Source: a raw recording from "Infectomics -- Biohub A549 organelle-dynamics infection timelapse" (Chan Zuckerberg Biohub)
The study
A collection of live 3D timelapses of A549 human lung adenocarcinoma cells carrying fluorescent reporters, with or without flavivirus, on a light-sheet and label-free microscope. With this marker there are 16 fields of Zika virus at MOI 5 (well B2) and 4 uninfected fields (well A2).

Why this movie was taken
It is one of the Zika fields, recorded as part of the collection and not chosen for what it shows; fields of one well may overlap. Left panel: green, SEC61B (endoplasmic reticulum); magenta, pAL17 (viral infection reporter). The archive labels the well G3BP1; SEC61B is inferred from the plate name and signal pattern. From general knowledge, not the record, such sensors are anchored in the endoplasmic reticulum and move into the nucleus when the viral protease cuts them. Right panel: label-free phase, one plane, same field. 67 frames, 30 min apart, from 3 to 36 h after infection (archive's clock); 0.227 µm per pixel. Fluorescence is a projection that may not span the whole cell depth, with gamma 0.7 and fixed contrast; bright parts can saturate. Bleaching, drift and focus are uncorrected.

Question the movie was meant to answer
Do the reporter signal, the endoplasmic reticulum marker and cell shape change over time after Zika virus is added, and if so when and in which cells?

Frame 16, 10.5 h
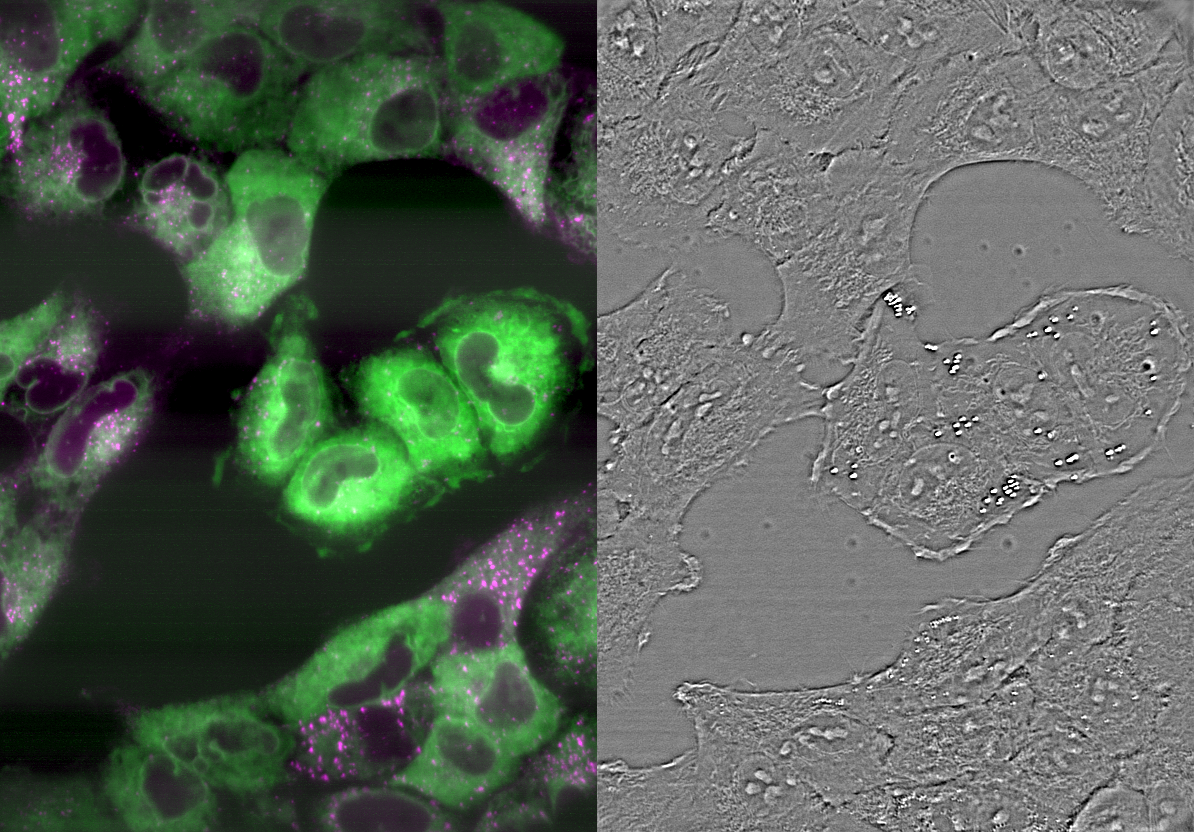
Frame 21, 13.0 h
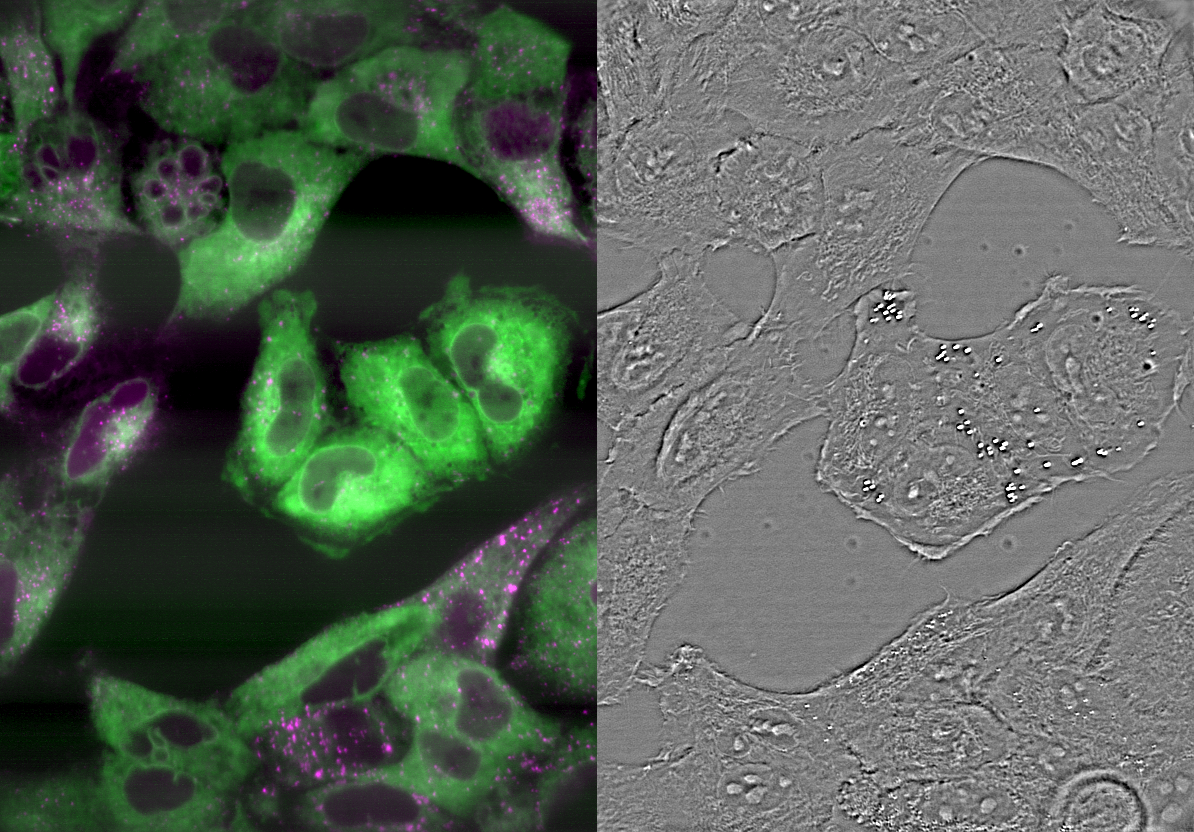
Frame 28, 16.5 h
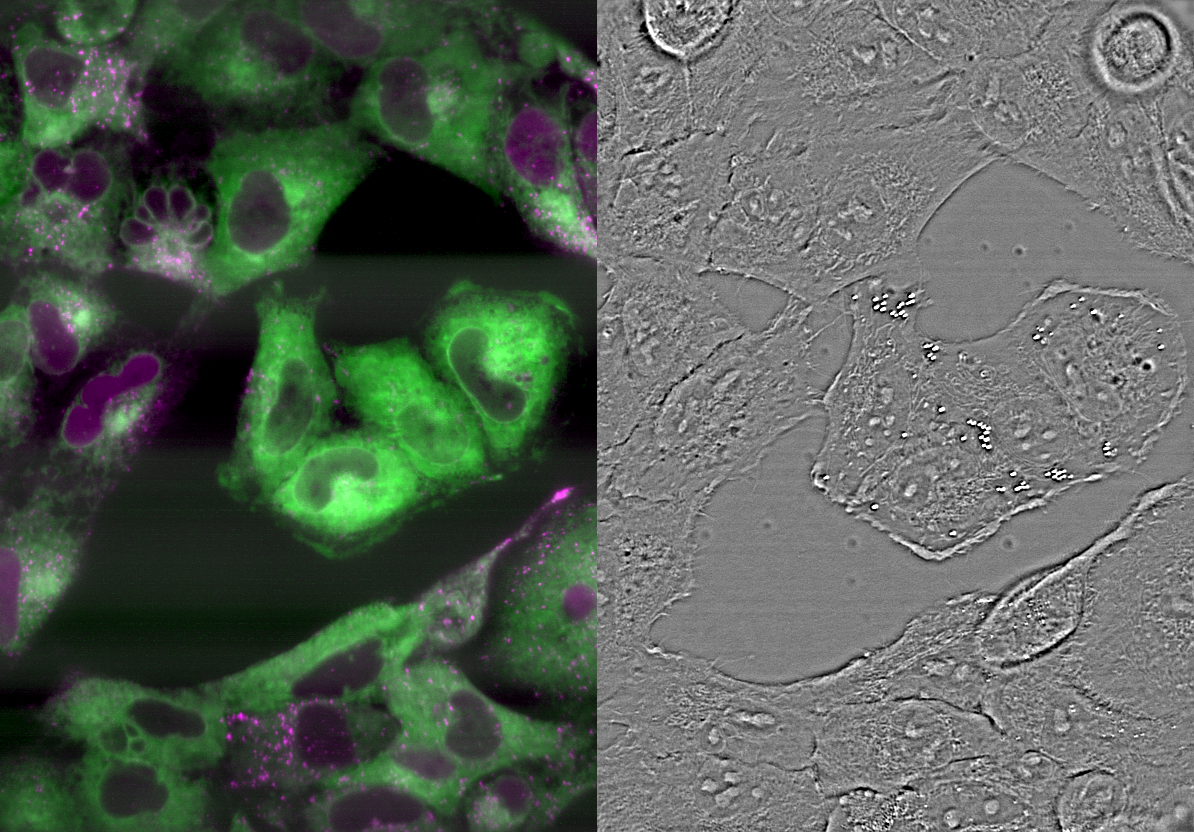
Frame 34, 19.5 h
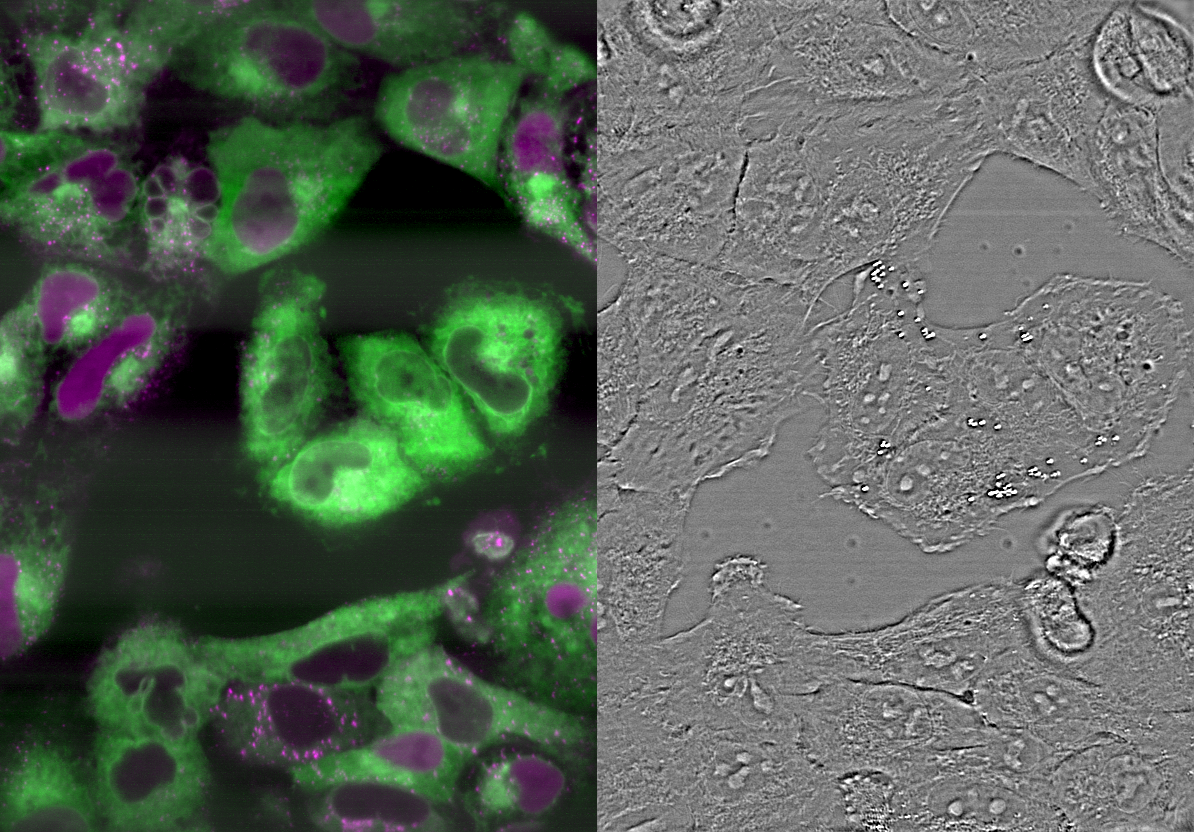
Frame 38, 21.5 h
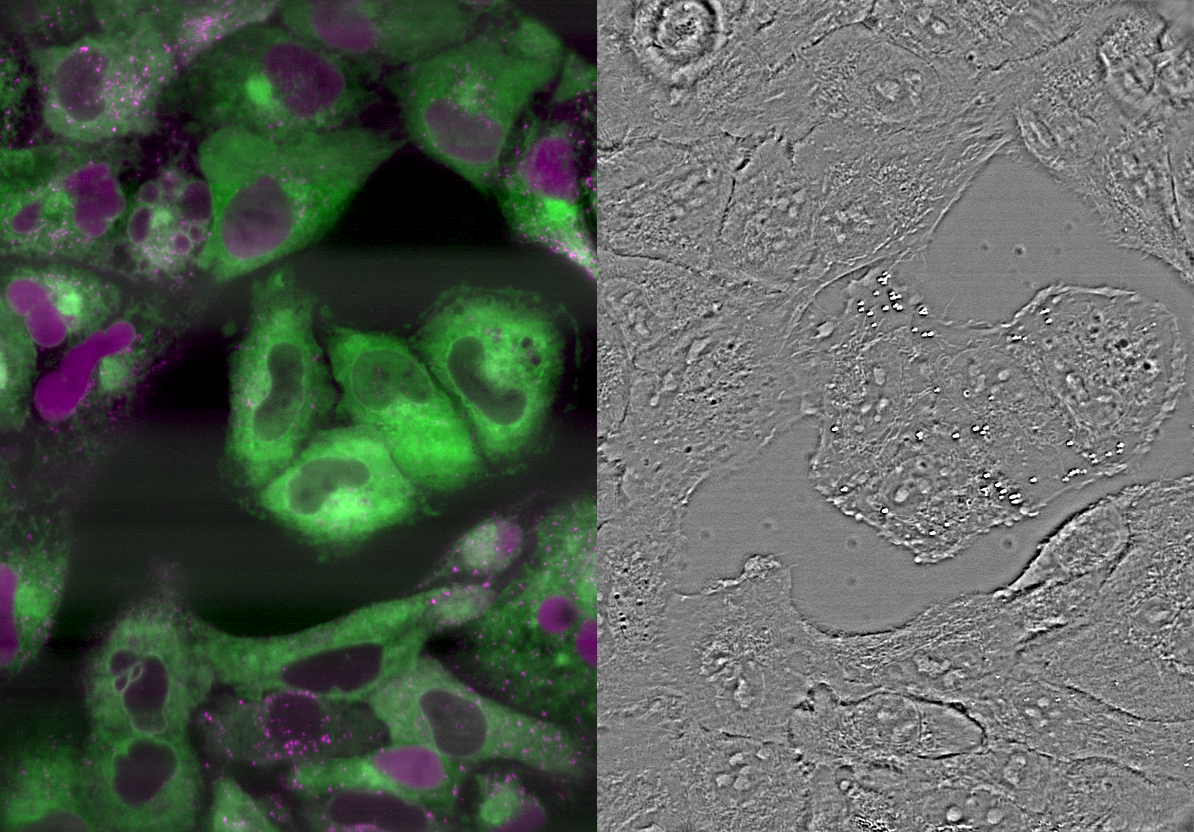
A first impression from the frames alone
An interphase nucleus opens and closes as a rosette for over 24 h, and its many small petals coarsen into a few large lobes. Seen: a few lobes at 10.5 h become about eight or more ER-rimmed petals by 13 h, a one-sided fan at 16-18 h, a rosette again at 19.5-21.5 h, then fewer, larger lobes around a sharp ER knot at 28-36 h. The petal pattern starts well before the pAL17 rise (about 23 h). Coarsening then coincides with the brighter knot and pAL17 filling all petals. Known: microtubule motors at the centrosome can fold soft nuclei, and failed fusion of chromosome groups makes multilobed nuclei. Inference: a mitotic defect or soft lamina may set up the petals, and virus-driven ER crowding may later reshape them. Petals could be merging, unfolding or overlapping in the projection.

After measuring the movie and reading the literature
Petal-shaped nucleus after division slowly smooths
In a Zika-treated well, one newly divided cell built its nucleus as about eight small petals around a central patch of membrane, and over a day the outline became four to six lobes with one dominant; nuclei in pieces also appear after division without virus, but whether virus reshapes them later is untested.

Two tests the finding needs could not be run: 3D tracking of each petal with chromatin, lamin and centrosome labels, and an unbiased count of division outcomes with and without virus. The cause of coarsening therefore stays open.

The rosette is real in the one cell named. Its mother, already two-lobed, rounds at 8.5-9 h and divides by 9.5 h. One daughter rebuilds two or three lobes. The other passes from a crescent at 9.5 h through three and four compartments to about eight ER-rimmed petals by 12.5-14 h. The pattern is laid down in the first hours after mitosis.

"Opening and closing" is not established. Ring, fan and arc hold nearly the same number of petals, so a turning bowl in a projection would look like this. Fewer, larger lobes late on are seen: about eight at 13 h, six at 22.5 h, four to six at 32.5-36 h. This fall rests on one observer's eye. The automatic count confirms only the rise, and the largest outline was already briefly large at 15.5-17.5 h. The archive's projection may omit depth, so overlap, turning and unfolding could produce part or all of the apparent merging; they could not produce the petals themselves.

Reporter enters all petals. Four measurable petals gain similar amounts from 24.5 to 32.5 h, though some intervals are uneven. That does not tell connected lobes from micronuclei.

Is Zika needed? Of six divisions followed, chosen for abnormal outcome, nuclei in four or more pieces arose in two of two infected and one of four uninfected. So virus is not required for fragmentation, but a raised rate is possible, and the complete ring was seen once, in an infected well. For coarsening the evidence is mixed: an infected pair stays in pieces to the end, which speaks against a viral effect; the one strongly fragmented uninfected nucleus also stays in pieces over about nine hours, which removes my closest control. An uninfected two-lobed nucleus becomes single in outline, but it had looked joined earlier.

A compact ER knot sits at the hub from about 19 h and brightens from 26 h while nuclear reporter rises. The peak measurement is noisy before that. Such knots recur in infected fields and were not noticed in the control frames viewed, though diffuse bright juxtanuclear ER was; knots were not counted. They resemble Zika's dense central ER matrix (PMC7708840). That the knot gathers the petals is inference from timing in one cell.

Lobed nuclei from faulty reassembly are known (PMC4350100; PMC10041653). What remains new is a day-long record of one striking example.

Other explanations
1. Zika-linked ER knot contributes to late coarsening: about 25%. For: the knot brightens about 1.7-fold (0.57 at 23.5 h to 0.97 at 30.5 h) as the large lobe dominates; the one uninfected nucleus with many pieces did not visibly coarsen over about 9 h; the infected sister went from 2-3 lobes to one large plus 1-2 small. Against: the reporter-positive infected pair in B_2_003003 stays in pieces to the end; part of the fall (8 to 6) precedes the main reporter rise.
2. Zika causes the faulty division: about 15%. For: published mitotic and centriole defects; lean of the counts. Against: similar nuclei without virus; selection of cases.
3. Projection, turning and unfolding only, no true merging: about 30%. Explains ring versus fan well; less well the lasting dominance of one lobe.
4. Motor folding of a soft nucleus maintains lobes: about 15%, untested; does not explain onset right after mitosis.
5. Focus or splicing artefact for the petals themselves: under 2%.
Shares overlap.

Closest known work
Nearest: PMC4350100 (opened): YB-1 knockdown in HeLa gives lobulated nuclei from faulty envelope reassembly at telophase, reduced by low nocodazole. Same: multilobed nuclei arising at mitotic exit. Differs: induced, HeLa, no virus. Left as new: only one day-long record of an eight-petal example in a Zika-treated A549 well.
PMC10041653 (opened): PPP6C loss; escaped anaphase chromosomes form micronuclei and misshapen nuclei. Similar route, different cause and cell.
PMC5303270 (opened by keyword): ZIKV gives supernumerary centriolar foci and spindle mispositioning; no passage on lobed nuclei found with the words searched.
PMC7708840 (opened): ZIKV makes dense central ER tubular matrix; not tied to nuclear lobes in passages read.
PMC5180086 (abstract only): ZIKV mitosis abnormalities in neural progenitors.
PMC8019731 (abstract only): microtubule/dynein-dependent neutrophil hypersegmentation during H. pylori infection.

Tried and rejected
Automatic petal count: usable only for f15-23; does not confirm the late fall. pAL17 as a continuity test: the lower-left petal is brighter by 0.06-0.15 throughout while the large lobe rises fivefold, which out-of-focus haze or thickness would give; small petals lag in some intervals; undecided. ER-knot peak search: jumps between structures, early ratios unreliable. Uninfected merging in A_2_000001, which I first took as a matching control: the nucleus was joined and heart-shaped at f24-27, looked like two at f30-35 and single at f40, in what may be a binucleate cell, so turning or unfolding explains it equally; withdrawn as proof of virus-free coarsening. Phase: confirms rounding and division, does not resolve petals. No blind frequency comparison was made.

